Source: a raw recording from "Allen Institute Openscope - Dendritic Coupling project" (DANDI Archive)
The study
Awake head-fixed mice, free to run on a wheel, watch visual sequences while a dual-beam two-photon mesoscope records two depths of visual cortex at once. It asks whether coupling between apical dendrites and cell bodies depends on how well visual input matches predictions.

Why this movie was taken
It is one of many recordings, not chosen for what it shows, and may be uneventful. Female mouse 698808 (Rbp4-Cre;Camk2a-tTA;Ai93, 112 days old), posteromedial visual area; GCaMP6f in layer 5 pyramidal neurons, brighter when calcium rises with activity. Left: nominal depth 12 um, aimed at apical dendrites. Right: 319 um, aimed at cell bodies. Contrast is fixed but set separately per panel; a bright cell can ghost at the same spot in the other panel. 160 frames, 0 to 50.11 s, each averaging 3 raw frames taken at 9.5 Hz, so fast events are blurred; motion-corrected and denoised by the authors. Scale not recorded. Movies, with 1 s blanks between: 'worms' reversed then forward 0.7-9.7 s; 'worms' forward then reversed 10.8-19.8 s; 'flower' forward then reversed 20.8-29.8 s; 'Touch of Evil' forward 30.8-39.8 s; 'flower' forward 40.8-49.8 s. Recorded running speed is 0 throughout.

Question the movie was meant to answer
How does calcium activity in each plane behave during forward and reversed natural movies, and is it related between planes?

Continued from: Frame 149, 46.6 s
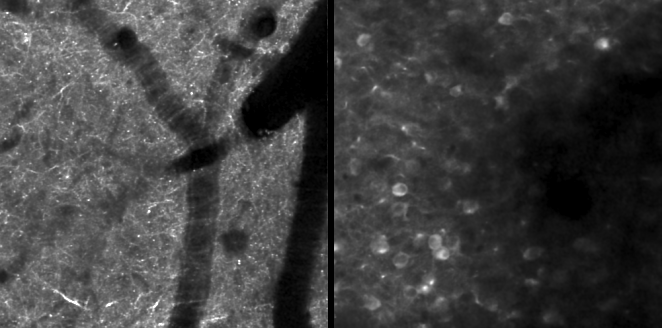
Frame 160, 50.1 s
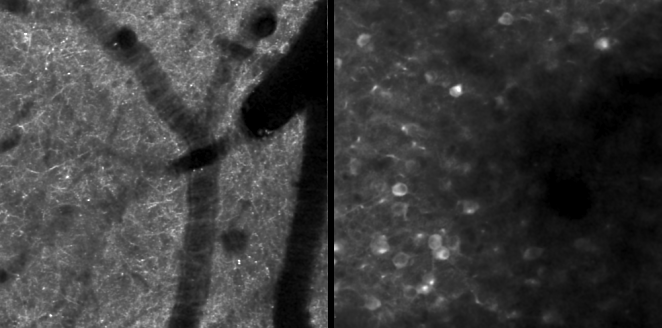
A layer 5 tuft that fired at 41.9 s fires again, and then one neuron fires persistently without an obvious tuft response. At 47.0 s, while the lower branches of 46.6 s are still lit, long branches along the upper edge and a cluster beside the upper vessel's left arm become intense. Most are the same branches as at 41.9 s, and the short deep process below them rises again, as it did then and, with some of them, at 4.7 s. This repeated pairing suggests one neuron seen at two depths. A second deep process flares too, but no soma does. The lower branches are mostly quiet by 47.3 s, and this tuft by 47.9 s.

From 48.2 s, calcium fills an upper mid-field soma. It stays very bright through 49.5 s and is decaying by 50.1 s, after the clip, so repeated spiking is more likely than one short burst.

At 48.8 s, the straight left branch and the left-edge deep cell light together for the third time, after 21.4 and 35.3 s. The branch is dark by 49.5 s, while the edge cell clears more slowly. Three joint events, with neither structure strongly active alone, argue for one cell, or two that share input. These recurring pairs fire during forward playback as well as reversed, so they give no sign that coupling depends on playback direction.

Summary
Layer 5 pyramidal neurons combine input near the cell body with feedback input to their layer 1 tufts. In other work, back-propagating spikes and dendritic calcium spikes link the two compartments. GCaMP6f reports here that both planes work in sparse, mostly sub-second to roughly two-second episodes, passed between small changing sets of cells and branches. Tuft groups lit at 4.4, 7.9, 11.7, 12.3, 15.1, 16.1, 26.2, 31.5, 32.5, 41.9, 46.6 and 47.0 s, and most were near baseline within about a second. Several were repeats of the same branches. Somata fired singly (9.1, 18.6, 39.1 s), as a neighbouring pair (22.4 s), in a loose group (42.9 s) or persistently (32.8 to 36 s, 48.2 to 50.1 s). Firing continued in blanks (20.2, 30.6, 40.3 s), so ongoing internal input probably contributes. Baseline fluorescence looks similar at start and end, with no lasting population shift.

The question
The movie answers this partly. Calcium activity in both planes is sparse and transient, and the planes are related. Four sets of layer 1 branches lit repeatedly, each with the same small deep structure: at 4.4 and 7.9 s; at 7.9, 16.1 and 26.2 s; at 4.7 (in part), 41.9 and 47.0 s; and at 21.4, 35.3 and 48.8 s. None of these pairs is explained by a ghost, and each follows a time course too similar (correlation 0.92 to 0.96) to be matched by shifting one plane in time. They are probably tufts with their trunks or somata, although no trunk is traced. Bright somata match less well: the soma near the 4.4 s tuft rose a sample late, while those at 1.3, 31.5 and 38.1 s are better single candidates. Somata at 9.1 and 39.1 s fired without an obvious tuft, which agrees with primary visual cortex, where about 40% of somatic events fade before the tuft but almost no tuft event lacks a somatic one (PMC6974354). Tufts without a bright soma here (32.5, 46.6 s) may therefore belong to cells outside the imaged section. No effect of playback direction is shown: broad tuft events occurred during forward play, and the forward 'flower' repeats evoked different tuft responses.

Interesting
First, the same tuft and deep structure fire together again and again, with several to tens of seconds between events, while the mouse sits still. This suggests whole-tuft events that reach the deep plane, rather than isolated branch events. It could also reflect separate cells sharing input. A volume scan tracing each trunk, or filling single cells, would decide.

Second, one left-side soma flared only twice, 2.2 and 2.1 s into the two forward 'flower' showings (23.0 and 42.9 s), while layer 1 responded differently. In another recording of this field two days later, the same place brightened weakly 2.0 to 2.4 s after one forward 'flower' onset but not after the other. It may be a sparse visual response, and many repeats of the clip would test it.

Third, dendrites darken before somata (5.4, 22.7 to 24.3, 31.8, 43.2 s). At 22.7 s the processes belong to the bursting cells, so faster decay in thin dendrites is likely there, as reported in other layer 5 cells (PMC6974354). In tufts, failed spike invasion remains possible. Faster imaging with somatic electrophysiology would distinguish them, and would matter for measuring coupling.

